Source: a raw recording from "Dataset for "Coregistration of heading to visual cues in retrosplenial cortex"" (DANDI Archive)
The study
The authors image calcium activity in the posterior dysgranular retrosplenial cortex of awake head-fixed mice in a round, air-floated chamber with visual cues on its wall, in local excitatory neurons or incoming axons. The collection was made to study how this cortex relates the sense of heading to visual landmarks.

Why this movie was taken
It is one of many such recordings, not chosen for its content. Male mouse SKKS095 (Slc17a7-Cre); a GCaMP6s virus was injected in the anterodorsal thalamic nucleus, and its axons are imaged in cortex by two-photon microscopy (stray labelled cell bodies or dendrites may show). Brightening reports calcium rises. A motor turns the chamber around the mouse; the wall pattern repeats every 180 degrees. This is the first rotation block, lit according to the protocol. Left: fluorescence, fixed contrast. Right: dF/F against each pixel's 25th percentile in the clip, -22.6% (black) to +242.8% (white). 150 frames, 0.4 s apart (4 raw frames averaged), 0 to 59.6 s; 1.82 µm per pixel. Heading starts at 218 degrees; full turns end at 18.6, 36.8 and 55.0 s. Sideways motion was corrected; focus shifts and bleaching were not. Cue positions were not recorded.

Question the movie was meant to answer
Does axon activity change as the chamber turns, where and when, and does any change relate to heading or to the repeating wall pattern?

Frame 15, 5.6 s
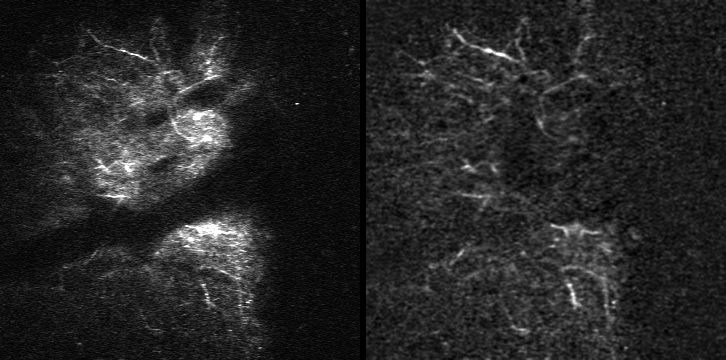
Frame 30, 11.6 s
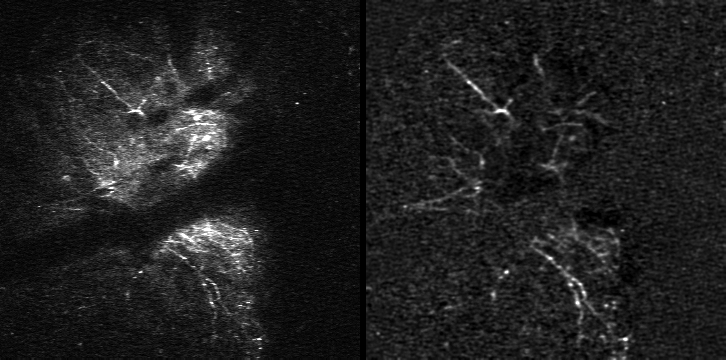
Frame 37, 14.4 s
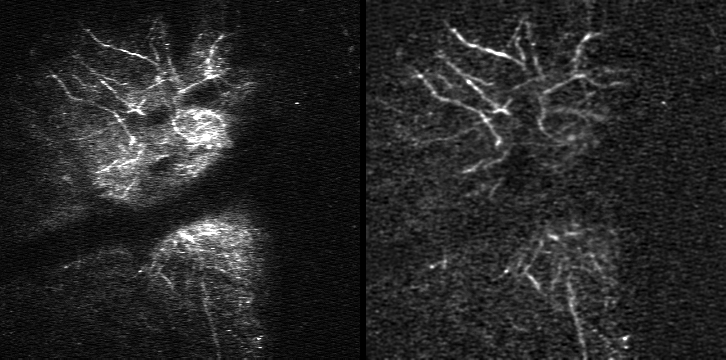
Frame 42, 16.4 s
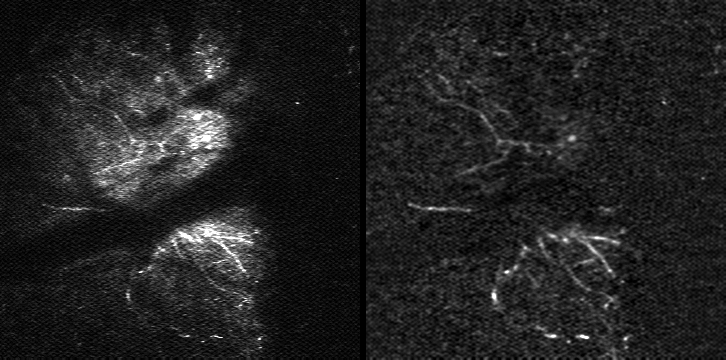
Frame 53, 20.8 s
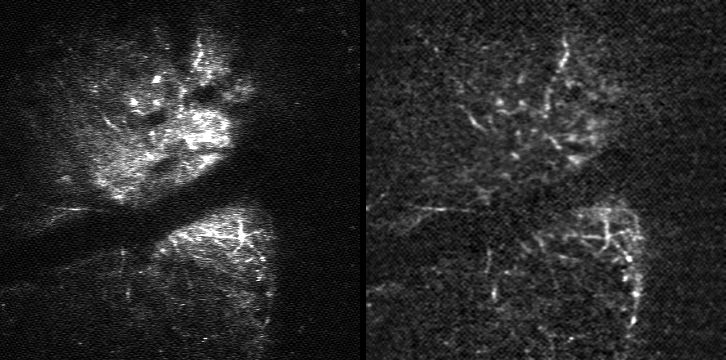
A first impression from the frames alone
Much of the strongest signal may come from dendritic tufts of retrogradely labelled cortical cells, not thalamic axons. Seen: smooth, unbeaded branches converge on nodes and brighten along their whole length together. At 14.4-16.8 s they narrow to a fork joined to one compact spot, and at 40.8-44 s radiating branches surround an arch. Other fibres, such as the lower-patch edge (10, 15.2 s) and the top strand (54.4 s), are clearly beaded. Known: retrosplenial cortex projects back to anterior thalamus, its excitatory cells express Slc17a7, and some AAVs are taken up by axon terminals. Inference: virus placed in the thalamus could label corticothalamic cells whose tufts reach this plane. Whole-tuft dendritic calcium events would help explain lockstep branches and weak heading tuning. Stray dendrites are allowed for in the background, but here they may dominate the signal.

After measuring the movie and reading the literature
"Thalamic axon" movie shows dendrite-like trees, origin unproven
In a recording meant to show nerve fibres arriving from the thalamus, some of the brightest flashes look by eye like dendrite trees of local cortical cells, and similar trees appear in four of five other recordings opened, but the measurements are mixed and how such cells could have been labelled is untested.

The movie was taken to show calcium activity of axons from the anterodorsal thalamus in retrosplenial cortex. The first reader thought that much of the strongest signal came from dendrites of cortical cells labelled backwards from the injection.

Limits first. A depth stack and histology would decide this, and neither exists here. A test of whether branches radiate from compact bright spots was null in this movie (8 spots, p = 0.44), and the spot under the clearest star scored low (15th percentile). Processes in a tree-rich movie were slightly thinner, not thicker, than in a beaded one (2.72 against 3.0 um). 'Unbeaded' is not shown: the main movie's bead index, 0.218, lies nearer 9 um beads (0.249) than a smooth line (0.063), and 5 um boutons would be invisible.

What is seen is branching trees that brighten together. At 41-45 s, 10 of 15 pairs of sites correlate at 0.70-0.88, up to 195 um apart. The fork at 14.4-16.8 s does less well: its arms correlate at only 0.12-0.46, and that episode looks partly like a field-wide burst. In the movie as a whole, only 15% of site pairs 20-50 um apart exceed 0.7.

The best structural hint comes from 16005700, which shows the same field (r = 0.74) with other processes in focus. Stubs there taper by eye, and the 41 s star sits over a 13.5 um body bearing two processes; a second spot inspected did not match.

Trees were seen, unblinded, in 4 of 5 other movies, hence in 5 of 6 movies and 4 of 4 mice with this one. 16005688 is mainly beaded (0.31 against 0.20 in 16005697), though some of its beaded strands also fork.

I keep local dendrites as the best explanation for some of the signal (about 80%) and for most of the strongest upper-patch events (about 55%); the latter was not measured. Thalamic axon arbors alone remain possible (about 18%). The labelling route is untested: retrosplenial cortex projects densely to anterior thalamus, but a serotype survey saw little retrograde uptake, and paper and record disagree on mouse line and virus. Heading tuning was at chance in all six movies over three turns, so nothing follows about it.

The nearest known result opened is tuft-wide calcium events in V1 (PMC6974354). New here is only that such trees may occur in fields labelled as ADN axons. The paper checked ROI morphology and kept one of each correlated group, so its conclusions are not shown to be affected.

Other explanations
1. Thalamic axon arbors: branch, fire as units, and closely spaced boutons look smooth at 1.82 um/px; AD/AV axons end in layer 1a (granular RSC, PMC8233040); 16005688 shows that beaded strands also fork. The calibre result and null radial test also fit this. Against: tapering stubs and the body with processes in 16005700. About 18% as the whole explanation; very likely true for some strands (lower-patch edge, 54 s strand). 
2. Several processes, of one kind or both, firing together in a field-wide burst and crossing in one plane: fits the 4-17 s episode (37% of sharp signal; seed map reaching the lower patch) and the weak correlation among fork arms. It removes the lockstep argument for that episode, not the tree shapes. 
3. Local labelling other than retrograde (leak, trans-synaptic passage, undeclared transgene): fits dendrites equally well; untested. 
4. Axons of other cortical cells infected along the needle track: low, untested. 
5. Focus shift or motion: fits the diffuse edge flashes (frames 88, 94, 129, 133; part of 104), not the fork-shaped events; about 2%. 
6. That dendrites explain weak heading tuning: cannot tell; cross-turn reliability was at chance in 6 of 6 movies, beaded one included (p = 0.23-0.88).

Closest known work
Nearest opened: PMC6974354. L5 apical tufts in mouse V1 show tuft-wide correlated calcium events (r = 0.92 between sibling branches); same whole-tree behaviour, but deliberately, sparsely labelled cells in another area. Left as new: only the suggestion that such trees occur in fields of this dataset labelled as ADN axons. 
PMC10082791 (opened): same data; reports unimodal heading tuning of ADN axons; no dendrites discussed in the parts read. 
PMC8439101 (opened): dense retrosplenial input to anterior thalamus, cortical input mostly layer VI, modest layer V; rat tracers, no AAV. 
PMC3785459 (opened): of six AAV serotypes only rAAV5 gave retrograde labelling (entorhinal to dentate); cites retrograde rAAV1 at larger doses; partly against routine retrograde uptake. 
PMC4617378 (abstract only): AAV9 transduces projection neurons from axon terminals; same mechanism, other purpose. 
PMC8233040 (opened): AD/AV axons in layers 1a and 3 of granular RSC; supports the axon rival. 
PMC8918919, PMC8937217 (opened, keyword search): thalamocortical axon imaging; passages returned do not discuss labelled local dendrites in the imaged field.

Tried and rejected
Radial test: null or worse in 4 comparisons (p = 0.44, 0.07, 0.75, 0.91), and low at the star itself in the main movie. Calibre: tree-rich movie slightly thinner, not thicker. Upper vs lower patch beading: not significant. Absolute smoothness: 5 um beads look smooth at this pixel size. Fork lockstep: 0.12-0.46. Heading reliability over three turns: chance in all six movies, no positive control. ROI snapping failed for the arch's left limb; 'top R' and 'isolated' fell on nearly the same process, so their r = 0.93 is not used. 
Could processing produce it? The movie is a single plane, not a projection, so averaging would not invent tree shapes, but fibres crossing within the optical section can look joined. Halving the pixels can hide boutons (shown with synthetic lines). Averaging 4 raw frames to 0.4 s hides short delays and inflates lockstep. Rigid registration leaves focus shifts. The excerpt is 600 of 7550 raw frames, about three turns, so tuning and rarer events are poorly sampled. The frames compared were picked for strong sharp signal.

